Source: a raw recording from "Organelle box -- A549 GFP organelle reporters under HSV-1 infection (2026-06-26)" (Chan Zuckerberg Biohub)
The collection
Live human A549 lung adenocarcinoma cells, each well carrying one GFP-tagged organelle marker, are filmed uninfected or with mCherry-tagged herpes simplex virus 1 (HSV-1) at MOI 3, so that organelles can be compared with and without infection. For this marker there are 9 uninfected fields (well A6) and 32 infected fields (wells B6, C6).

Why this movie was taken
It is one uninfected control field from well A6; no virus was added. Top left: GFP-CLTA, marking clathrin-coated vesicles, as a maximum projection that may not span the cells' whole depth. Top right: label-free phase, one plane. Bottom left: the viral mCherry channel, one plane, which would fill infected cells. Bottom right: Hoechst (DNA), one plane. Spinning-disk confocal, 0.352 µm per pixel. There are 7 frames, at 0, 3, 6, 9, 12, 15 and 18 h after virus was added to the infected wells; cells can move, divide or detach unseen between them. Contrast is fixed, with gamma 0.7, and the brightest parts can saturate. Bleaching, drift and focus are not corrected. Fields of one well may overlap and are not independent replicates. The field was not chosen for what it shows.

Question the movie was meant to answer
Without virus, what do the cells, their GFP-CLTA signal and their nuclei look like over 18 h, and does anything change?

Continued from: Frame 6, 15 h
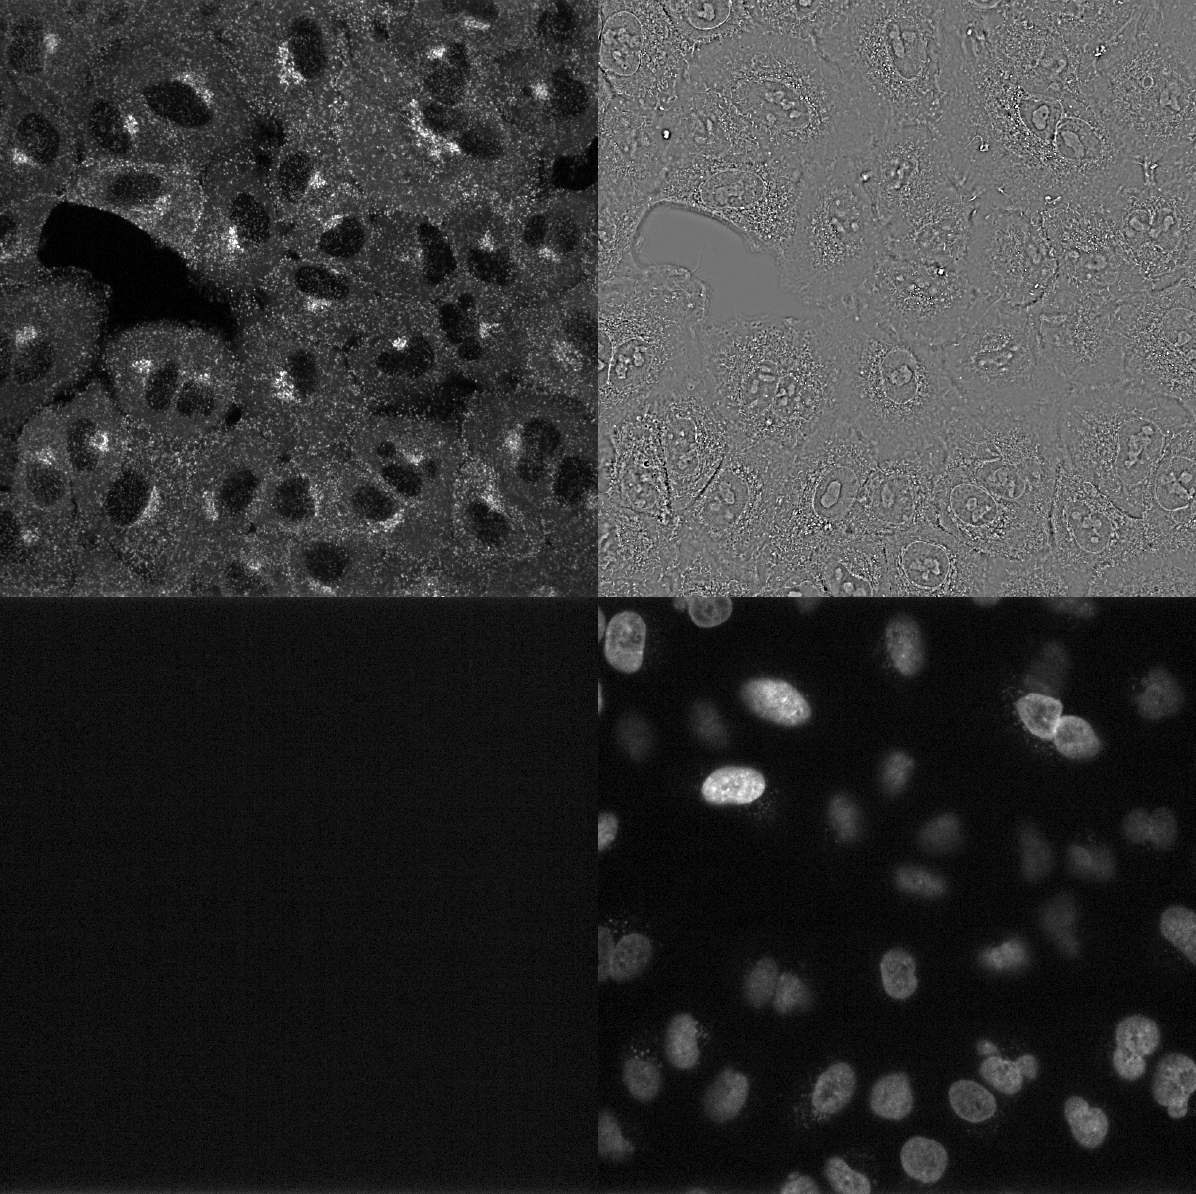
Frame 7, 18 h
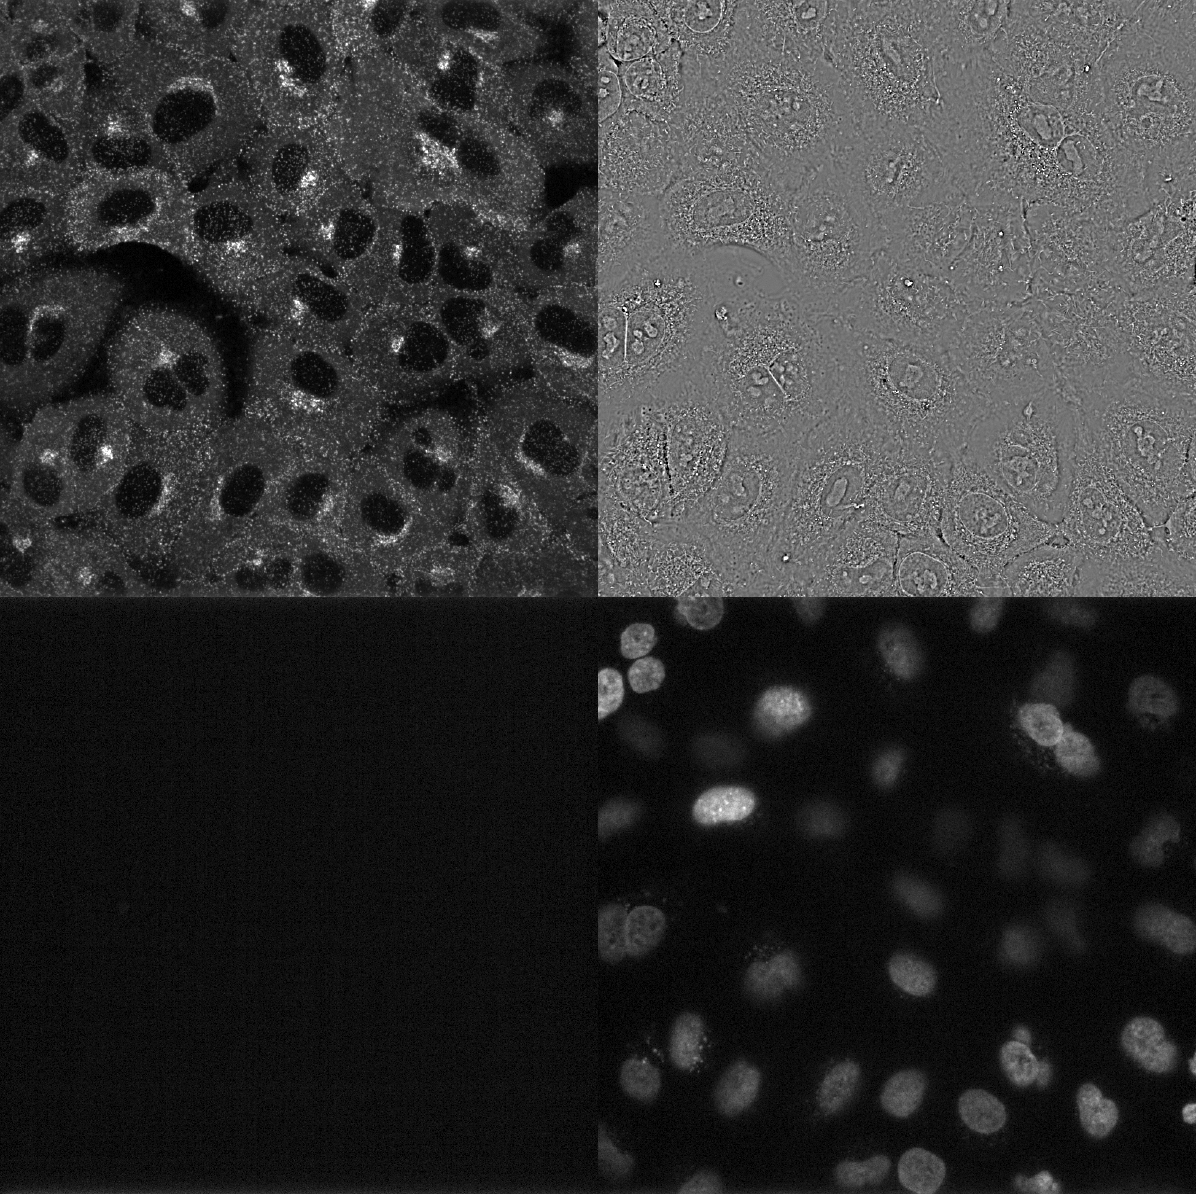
The uninfected sheet keeps proliferating and has almost sealed. At the upper left, a large nucleus has given way to two small, compact ones in adjacent small cells, probably after an unseen division. A narrow arc without much GFP-CLTA remains between the bright-nucleus cell and the cell below, but phase shows flat, textured lamellae across most of it, leaving at most a small bare crescent. Spreading cells have thus covered the substrate with thin cytoplasm too poor in clathrin to show.

That lower cell's two nuclei now press together and their clathrin clusters have converged on one side. A straight phase line runs between the nuclei without reaching the cell margin, as in the long-standing touching pair. This favours a binucleate cell, whose microtubules probably gather both clusters. A neighbour at the left edge also shows two touching nuclei.

Several nuclei right of the opening have faded and blurred without dividing, while their outlines remain in the clathrin projection, so they probably lie out of the Hoechst plane.

The multilobed nucleus and touching pair persist, as do both clathrin pools, and mCherry remains absent. The baseline therefore includes division, crowding and shifting clusters, without sustained clathrin loss.

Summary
Clathrin sorts membrane at two main sites in these A549 cells. GFP-CLTA marks scattered puncta, probably mostly plasma-membrane pits and endosomal carriers, and a perinuclear cluster, probably trans-Golgi and recycling endosomes. Both pools persisted through growth and movement. At 0 h the cells formed an incomplete sheet with about 30% of the field bare, and one pair was finishing division. By 3 h those daughters had flattened, and each had a perinuclear cluster. Cells crawled into the small gaps and the large opening in every interval; its bare area fell from about 8,000 µm² at 0 h to 3,300 at 9 h and 1,150 at 15 h. At 12 h another late-mitotic pair lacked clear clusters; by 15 h both daughters had them, which fits the known dispersal of the Golgi in mitosis and its reassembly in each daughter (PMC8834581). Two nuclei replaced one at several sites between 9 and 18 h, probably after unseen divisions, although migration also changed who was in view. By 18 h thin lamellae had almost sealed the sheet. Two nuclei in the cell below the opening had moved together, and their clusters had converged.

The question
Without virus, the cells stay attached, spread, move and proliferate, from about 30 to 45–50 nuclei in view, so the baseline changes in density and shape but shows no widespread death. Clathrin puncta and clusters persist from 0 to 18 h; clusters shift around nuclei, and the one clear loss was in a late-mitotic pair at 12 h, reversed by 15 h. GFP-CLTA within cells stayed within about 20% of its starting level. Most nuclei stay oval with visible nucleoli when in focus, but lobed and touching ones occur from 0 to 18 h. mCherry stays at background throughout, whereas it clearly rises by 9 h in an infected field. Three other fields of this well also filled in. The movie answers clearly for overall appearance, but only partly for amounts: projection depth, uncorrected focus and bleaching limit intensity comparisons, and 3 h gaps hide most divisions. One field cannot represent the population or, alone, show an HSV-1 effect; the infected field checked was already nearly confluent at 0 h, so starting density must also be matched.

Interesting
1. The cell below the opening probably became binucleate: it had one nucleus at 12 h, two with separate clusters at 15 h, and pressed nuclei with adjoining clusters at 18 h, like the touching pair present since 0 h. Failed cytokinesis with centrosomes regrouping is likely (moderate confidence). Membrane and centrosome markers filmed every few minutes would test it.

2. Hoechst specks increase in apparently healthy cells: about 15–33 were detected per frame up to 9 h and 62–82 from 12 h, nearly all within 10 µm of a nucleus, and they also increase in three other uninfected fields. So many fine dots fit micronuclei poorly; dye held in lysosomes or cytoplasmic DNA could explain them. Mycoplasma is not excluded, but Hoechst dots alone often mislead and mycoplasma tends to ring the cell surface (PMC12270630) (specks clear, cause uncertain). LysoTracker, membrane plus DNA staining and mycoplasma PCR would separate them.

3. The bright-nucleus cell keeps strong Hoechst from 6 to 18 h without visibly dividing. From 9 h its nucleus is about 1.5 times the median area and 2–3 times as bright per area, which favours extra DNA (low to moderate confidence). Lower dye export is less likely: only about 6% of A549 cells were dye-excluding in one study (PMC6000669), so retaining dye is the norm. Focal position could also contribute. Z-stacks, an ABCG2 inhibitor and DNA-content measurement after fixation would distinguish these.

